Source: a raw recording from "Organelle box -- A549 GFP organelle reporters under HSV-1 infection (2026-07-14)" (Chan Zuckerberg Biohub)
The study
Live A549 human lung adenocarcinoma cells, each well carrying one GFP-tagged organelle marker, were left uninfected or infected with mCherry-tagged herpes simplex virus 1 (HSV-1) at MOI 3 and imaged by spinning-disk confocal every 3 h.

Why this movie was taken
It is one uninfected control field (well A2) of 18 control and 32 infected fields with this marker, collected as a systematic set and not chosen for any event. Top left: GFP, labelled by the archive as EDC4 (P-bodies). That name is doubtful: the pattern matches ATG101 (autophagosome formation sites) on its other plates, so two lines may have been swapped. Top right: label-free phase, one plane. Bottom left: virus mCherry, which would fill infected cells, one plane. Bottom right: Hoechst (DNA), one plane. Seven frames, at 0 to 18 h after virus was added to the infected wells; no virus was added here. 0.351 µm per pixel. GFP is a maximum projection that may not span the cells' whole depth; fluorescence is shown at gamma 0.7, and the brightest parts can saturate. No bleaching, drift or focus correction. Cells can move, divide or detach unseen between frames.

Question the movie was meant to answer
Without virus, what do the GFP pattern, cell shape, cell number and nuclei look like over 18 h, as a baseline for the infected wells?

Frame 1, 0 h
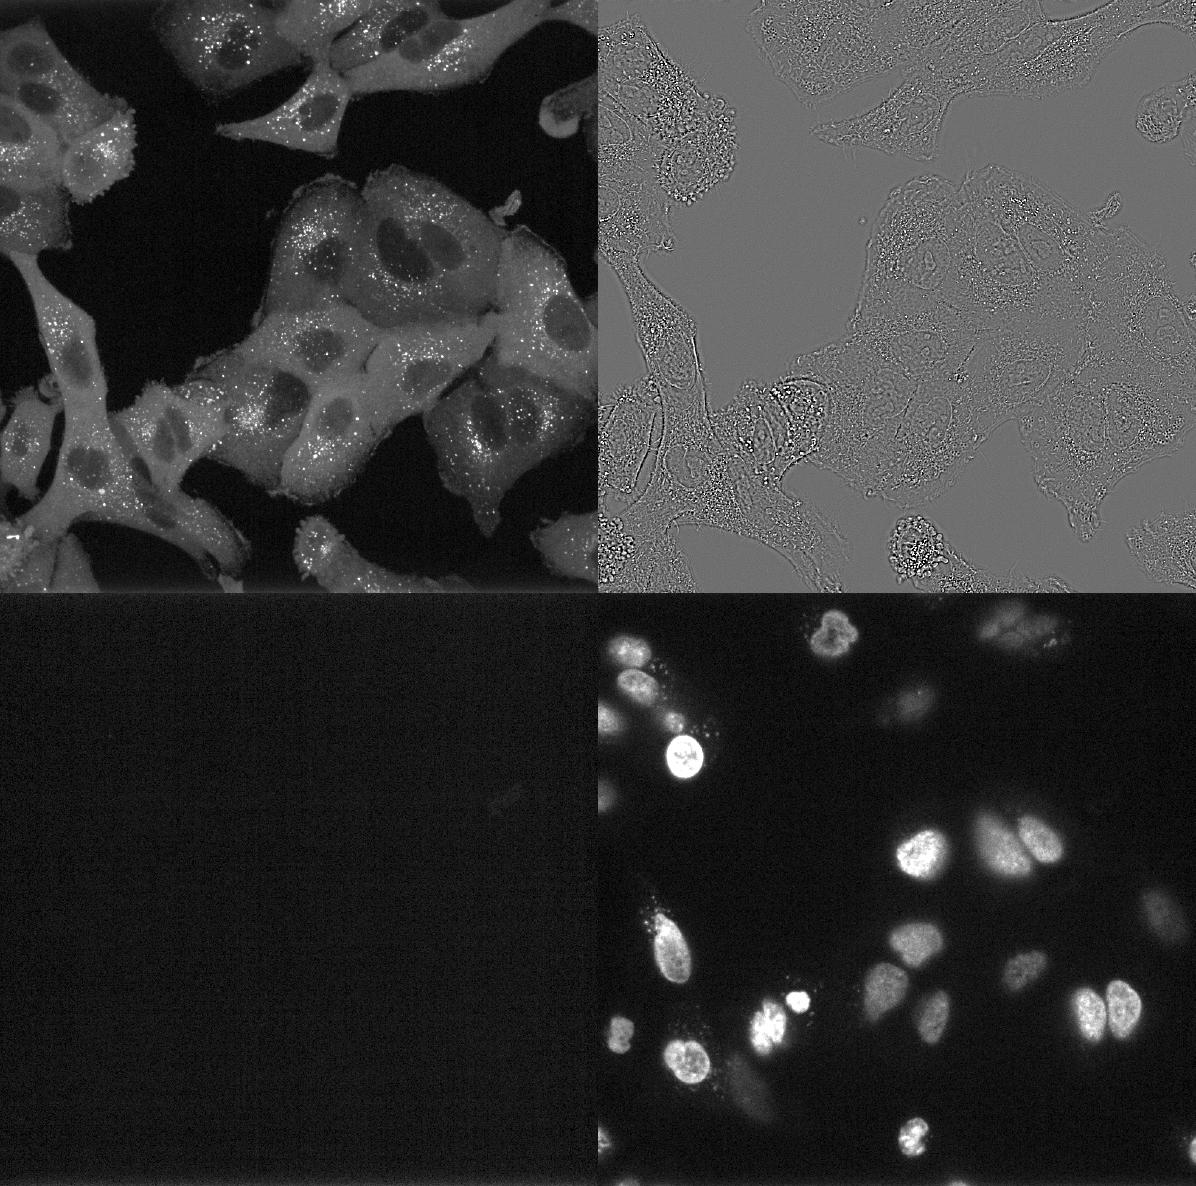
These A549 cells are lung carcinoma cells that keep an epithelial habit, growing as adherent islands that cover a little over half of the field, with free space to spread into. The GFP marker has two pools, a diffuse cytosolic one largely excluded from nuclei and dozens of puncta per cell, many of them gathered beside the nucleus. If it is EDC4, the puncta are P-bodies, RNA-protein condensates where the mRNA decapping machinery and untranslated mRNAs collect. If it is ATG101, a subunit of the ULK1 complex, they are sites where autophagosomes start to form. This pattern alone does not decide between them, although dozens is more than the 3 to 9 P-bodies usual in mammalian cells (PMC3534667). HSV-1 is known to alter both mRNA turnover (PMC7925104) and autophagy (PMC9655901), so this uninfected well shows how far puncta, shape and nuclei drift without virus.

At 0 h the population looks mostly healthy: cells are flat and spread, some elongated, and mCherry is essentially absent, as expected. Several nuclei lie in tight pairs that could be taken for binucleate cells, but in the central and lower-right pairs a phase boundary runs between the nuclei and each has its own cluster of puncta, so these are probably neighbouring cells. Some nuclei are lobed, probably reflecting the unstable genome of this line.

A few cells look stressed. One with a ruffled edge has a compact, very bright nucleus. A small cell near the bottom edge is covered in blebs and has clumped chromatin. A small dense DNA body beside a tight nuclear pair lies in a rounded, vacuole-filled body, perhaps a dying or engulfed cell. Hoechst specks near some nuclei are probably dye in lysosomes or engulfed DNA. No clear mitosis is visible. Differences in Hoechst brightness partly reflect the single focal plane, so they cannot be read as DNA content.

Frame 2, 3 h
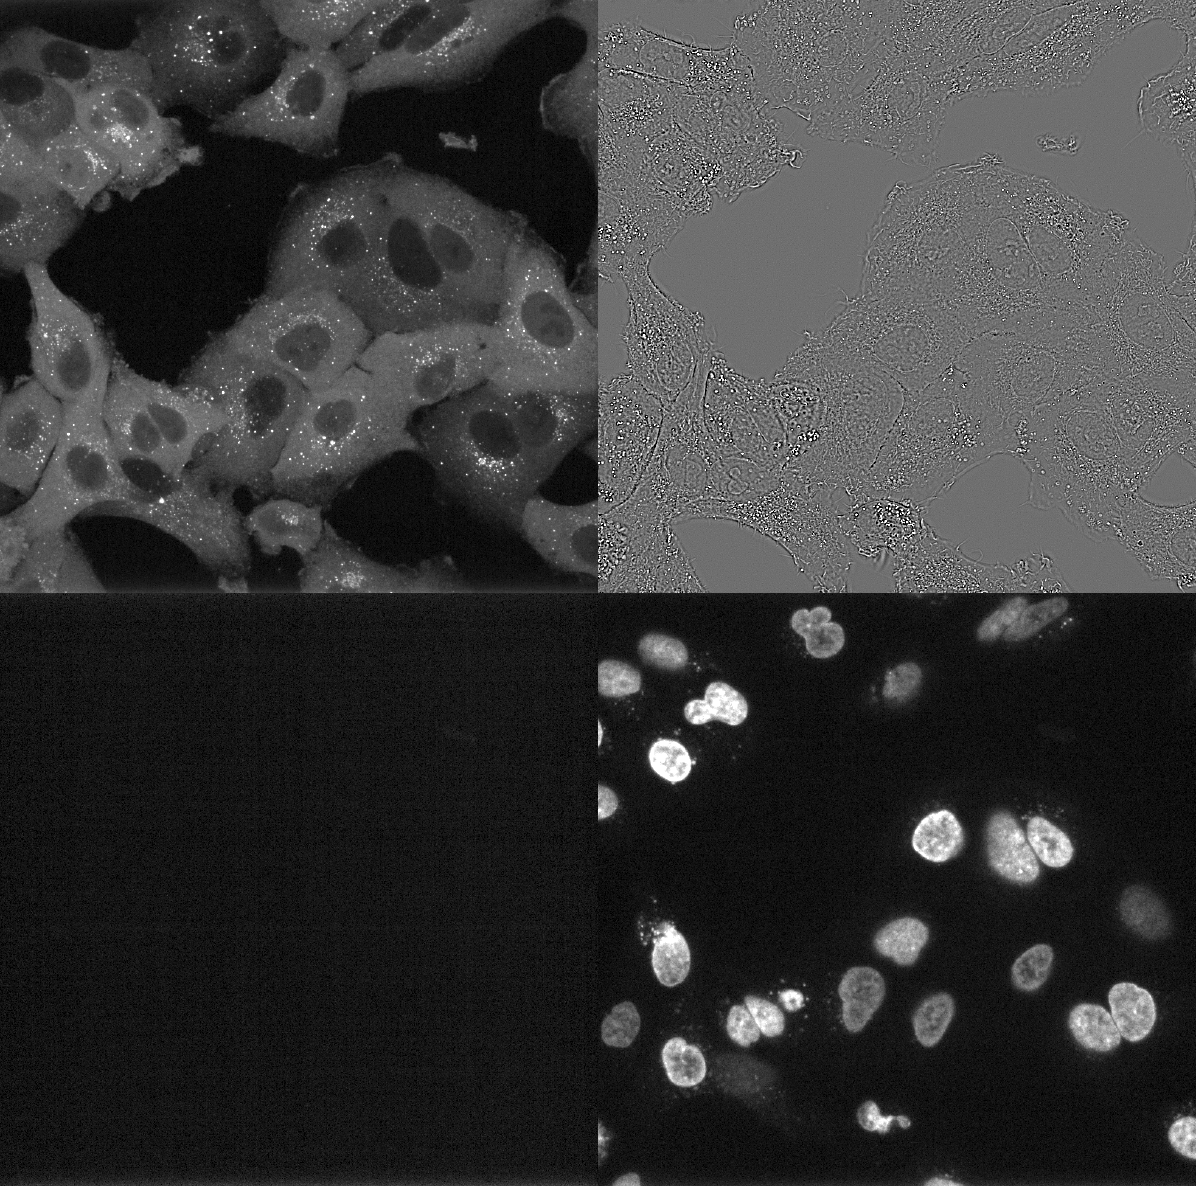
The cells are spreading and tightening their contacts, so that cells now cover about two thirds of the field instead of 58%. The narrow cell at the left has broadened, and the lower-right cells now nearly meet. Many nuclei look broader and smoother, probably because the spreading cytoskeleton flattens them, though the Hoechst plane is also in better focus than at 0 h. Recovery from handling or a medium change could explain the spreading.

The puncta thin out in the same interval: bright ones fall by nearly a third per unit of cell area, while the diffuse pool hardly changes. Flattening would spread the same puncta over more area, but their total number also drops a little. A brief stress response that fades after handling could contribute, since both P-bodies and autophagy initiation respond to stress. Many puncta are still perinuclear.

The ruffled cell is still alive: its bright nucleus is intact, about the same size and shows chromatin texture, so the stress suggested at 0 h has not led to death. In the lower-left cluster the tight pair is now clearly two apposed nuclei, either in one binucleate cell or in two sister cells pressed together. The dense DNA body beside them is now a small ring within a rounded, vacuolated phase structure, perhaps an engulfed cell being digested. The blebbing cell near the bottom edge has moved about 13 µm and spread a little, but its nucleus is drawn into a lobe and tail, so it may still be stressed or dying.

mCherry stays absent, and no mitosis is visible.

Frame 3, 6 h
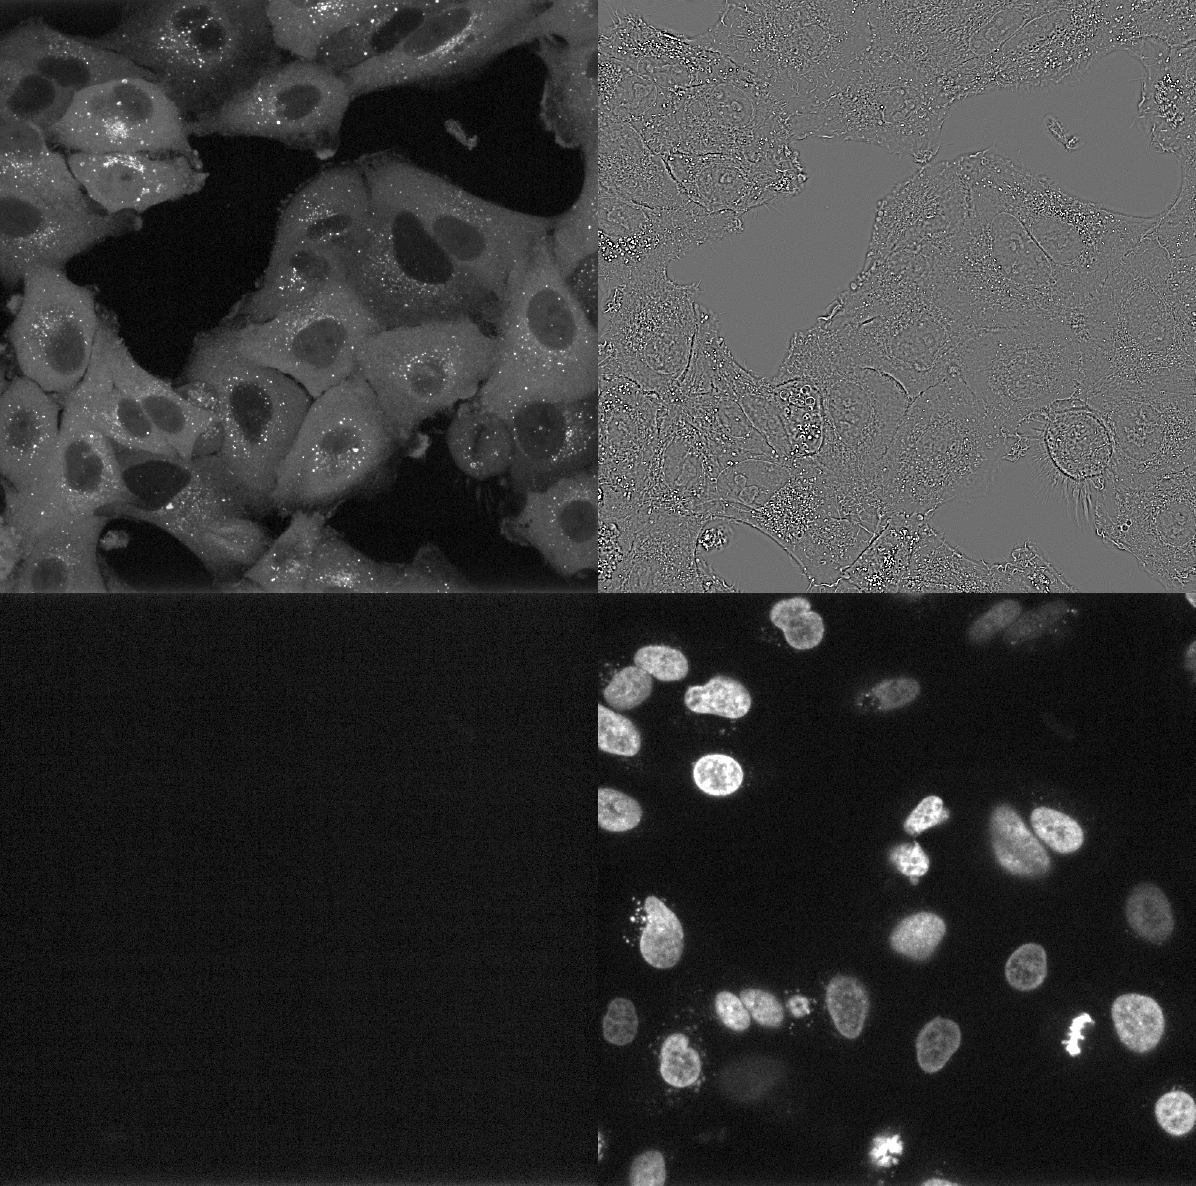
The population is now proliferating: the cell with a single large, bright nucleus at the left side of the central island has probably divided. Two smaller, irregular nuclei stand in its place, consistent with daughters re-forming their envelopes within this 3 h gap. They still seem to touch through a narrow point of Hoechst signal, and a small DNA lump beside one of them could be a mis-segregated fragment.

In the lower-right cluster, a cell has rounded up, leaving retraction fibres attached to the substrate, and its chromosomes form a dense bar, a metaphase plate seen edge-on. Its neighbour's nucleus, pressed against it at 3 h, remains in interphase, which confirms that these were separate cells. The mitotic cell shows few puncta. In other human cells P-bodies disperse in mitosis (PMC3534667) and autophagy initiation is repressed (PMC7138195), so this does not settle the marker, and rounding may also lift puncta out of the stack.

Near the bottom edge, the small cell that had blebs at 0 h now holds clumped, bright chromatin with short arms. The clumps resemble prometaphase chromosomes, but the cell is flat and triangular, with none of the rounding that the metaphase cell shows in this same frame. Chromatin condensing in a dying cell is therefore the likelier reading, with a failing mitosis still possible. mCherry stays absent.

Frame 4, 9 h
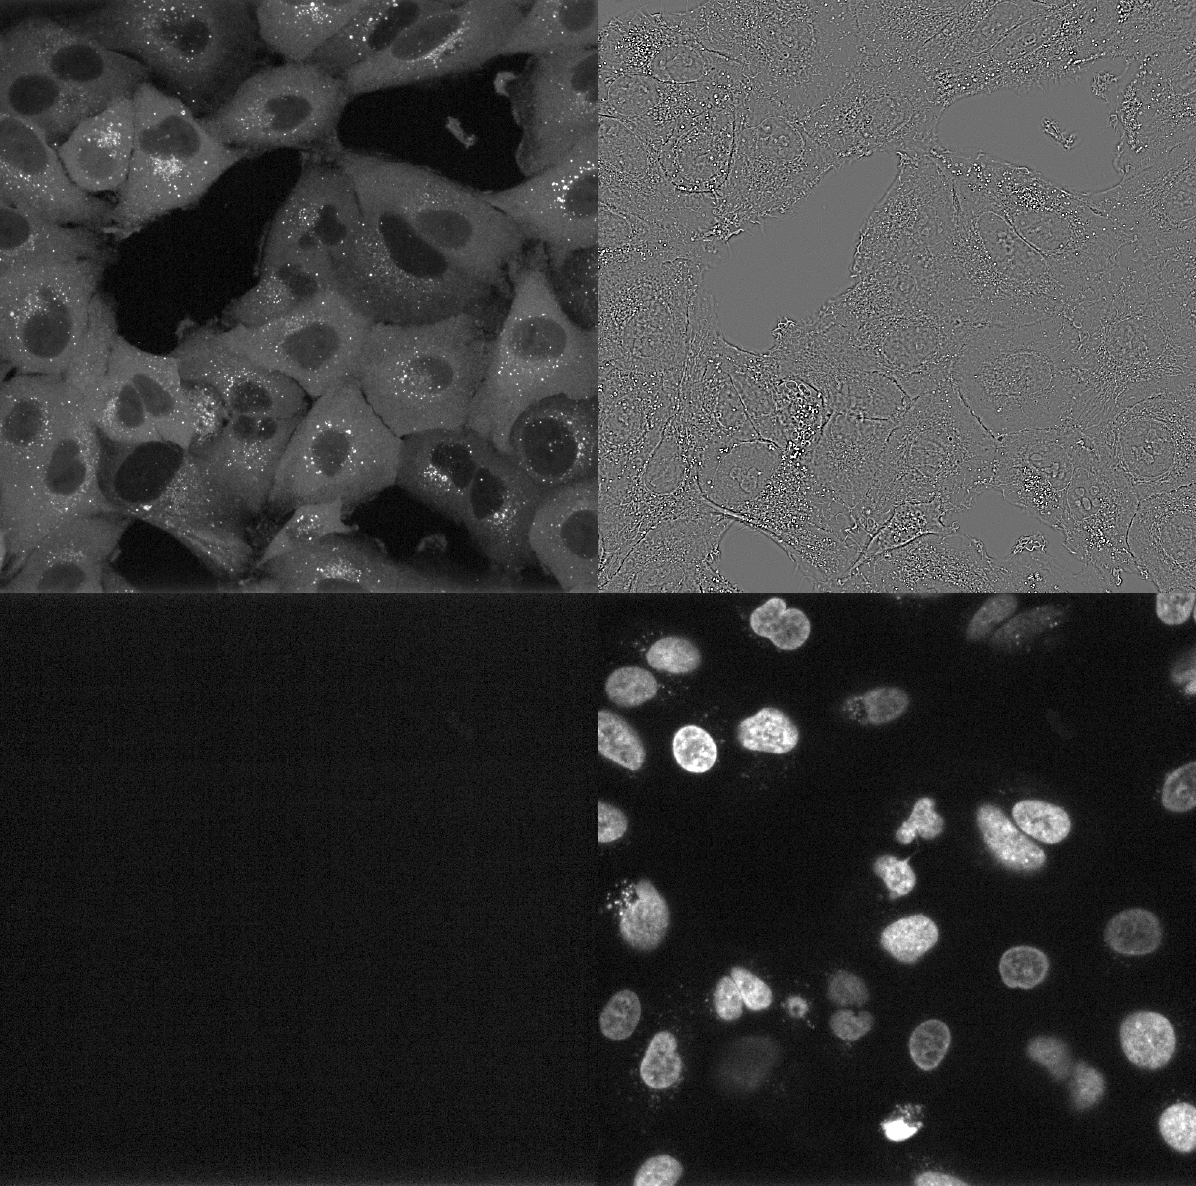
The culture keeps proliferating. The cell in metaphase at 6 h has finished mitosis: two smaller, decondensed nuclei lie in a respread pair, although no clear border yet separates them. The daughters again exclude the marker from their nuclei and show bright juxtanuclear puncta, so the scarcity in mitosis was reversible, whether the puncta dissolved or simply left the stack. Left of centre in the lower island, a single oval nucleus has been replaced by two small ones, so this cell probably went through mitosis unseen within 3 h. A fine boundary already runs between the two nuclei and on across the cytoplasm, so cytokinesis is well advanced or complete.

The central daughters remain lobed, and a fine Hoechst thread extends from one to the other, probably a chromatin bridge, strengthening the case for mis-segregation. In other cultured cells such bridges commonly outlast mitosis and persist for hours into interphase (PMC7347108).

Near the bottom edge, chromatin has collapsed into a very bright cap with scattered fragments. Because that cell is narrow and angular rather than rounded, apoptosis remains likelier than mitosis, though a failing mitosis remains possible.

At the left, the lobed-nucleus cell has moved about 20 µm past its neighbour into free space, while the bright-nucleus neighbour, well spread at 6 h, has drawn in to a smaller body. mCherry stays absent.

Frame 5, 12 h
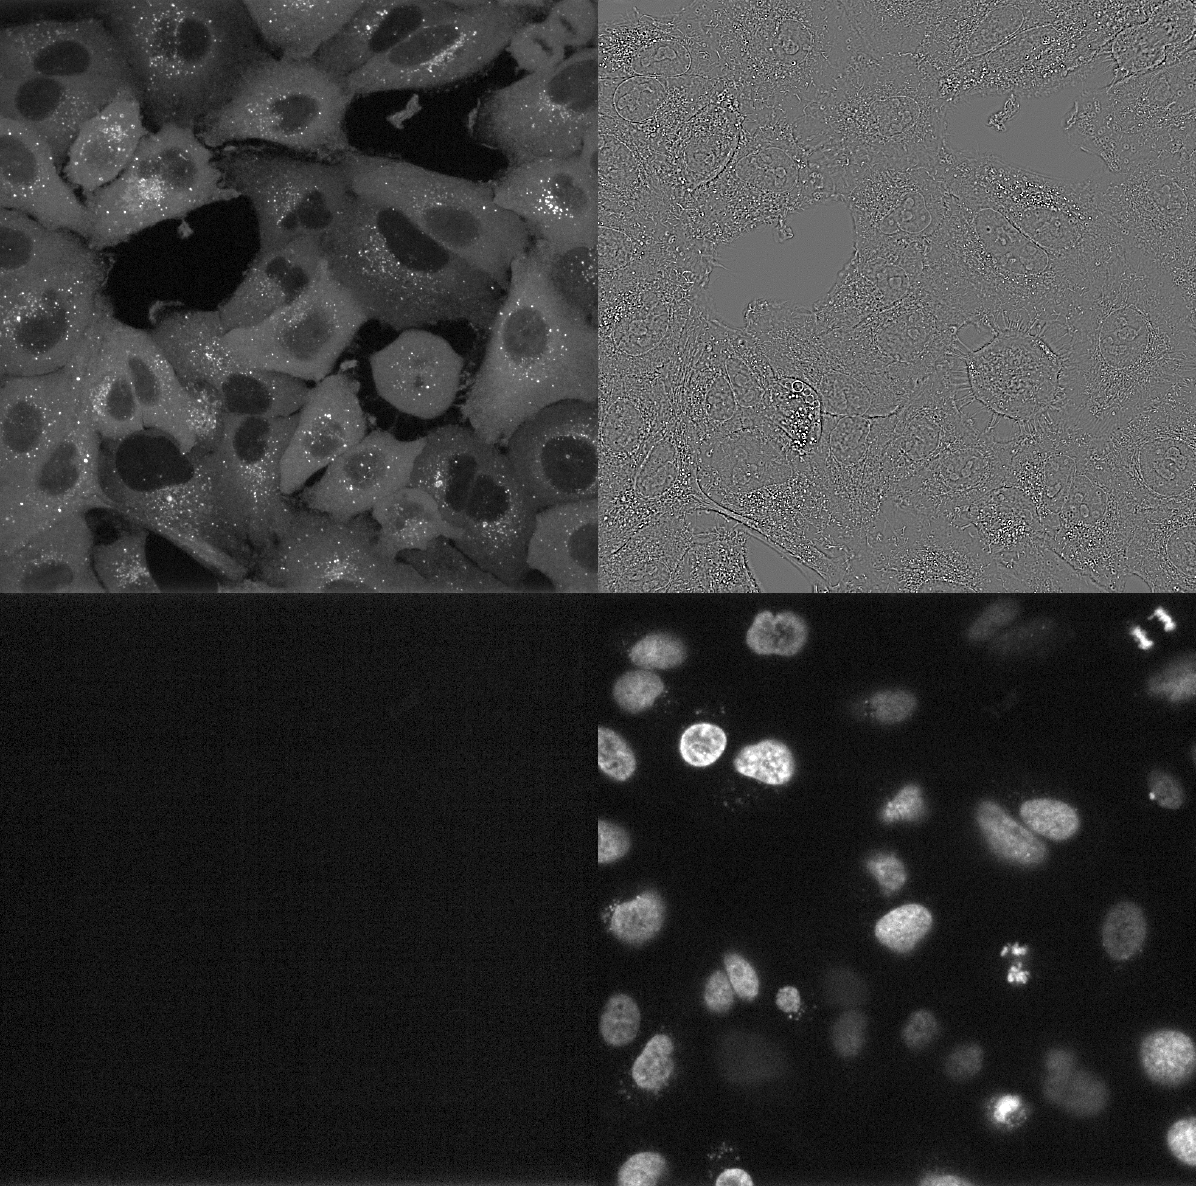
Proliferation continues, with two cells caught in division. Near the upper right corner, two parallel chromatin plates mark anaphase. In the central-right cell, which has rounded up on retraction fibres, chromatin forms two ragged clumps with outlying pieces, probably anaphase with poor segregation. Its marker fills the former nuclear area, as expected once the envelope breaks down, and several puncta remain, so mitosis does not abolish them. Below it, one interphase cell has become two small cells separated by a cleft, having divided within 3 h.

The central daughters' nuclei look smoother and the thread is not visible, but this Hoechst plane is blurrier across the field, so neither change can be taken as real. The lower-right daughters' nuclei are pressed together with no clear border between them, so failed cytokinesis is possible.

The compact cell with intensely bright DNA has moved about 37 µm into the neighbouring gap. Its total DNA signal is close to that at earlier times, which supports one cell having moved rather than two being confused. Its DNA is still a condensed clump with scattered pieces, so apoptosis remains the likelier reading. Cells also advance into the large central-left gap, and cover now reaches about 85% of the field. mCherry stays absent.

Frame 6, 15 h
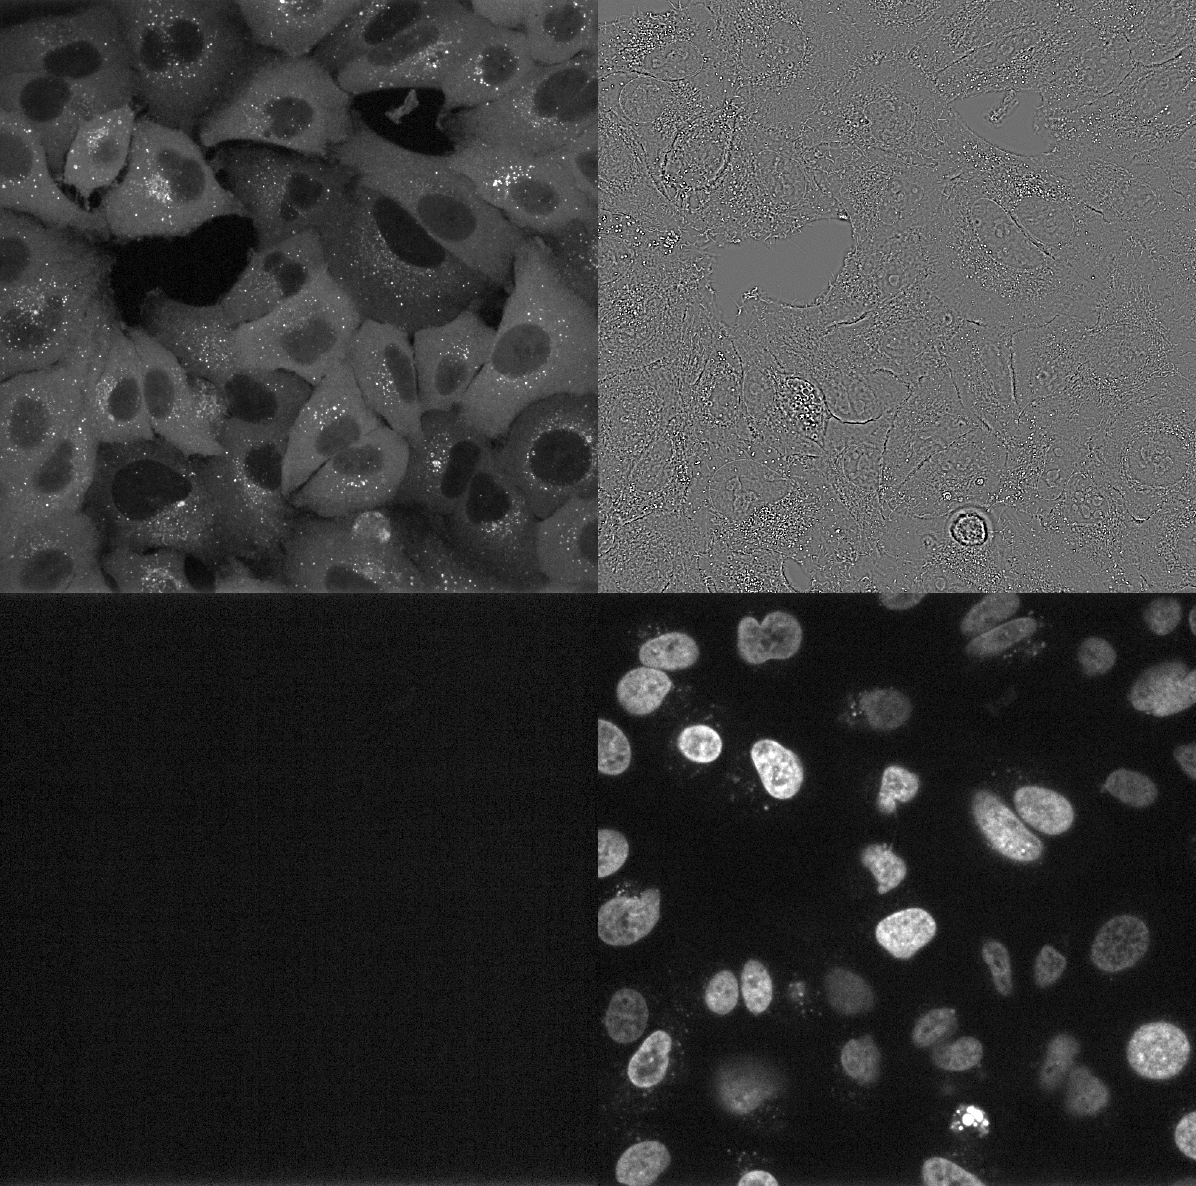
The population keeps growing and closing its gaps while one cell dies. Both divisions caught at 12 h have finished: the upper-right anaphase has given two small round nuclei about 27 µm apart, and the central-right cell two respread daughters whose contact and spreading fill the space left by rounding. Their decondensed nuclei exclude the marker again, as expected once envelopes and nuclear transport are restored. The central-right nuclei are small and irregular but without obvious stray fragments in this plane, weakening my poor-segregation reading.

The central daughters' nuclei are still notched, and with sharper focus a very faint Hoechst thread again spans the gap between them, ending on a small spike of one nucleus. The probable chromatin bridge has therefore survived about 9 h while the nuclei moved apart. In other cells bridges last about 10 h on average and are broken by actomyosin pulling (PMC7347108), so this one is within the usual range, and tension on it could help to keep the nuclei misshapen.

Near the bottom edge, the compact cell has shrunk into a refractile ball with condensed marker and chromatin broken into dense beads. This strongly favours apoptosis. A failed mitosis could have triggered it, but the cell showed no mitotic rounding.

The DNA in the vacuolated body at the lower left has faded to specks, partly through focus and perhaps partly through digestion. Puncta persist; mCherry stays absent.

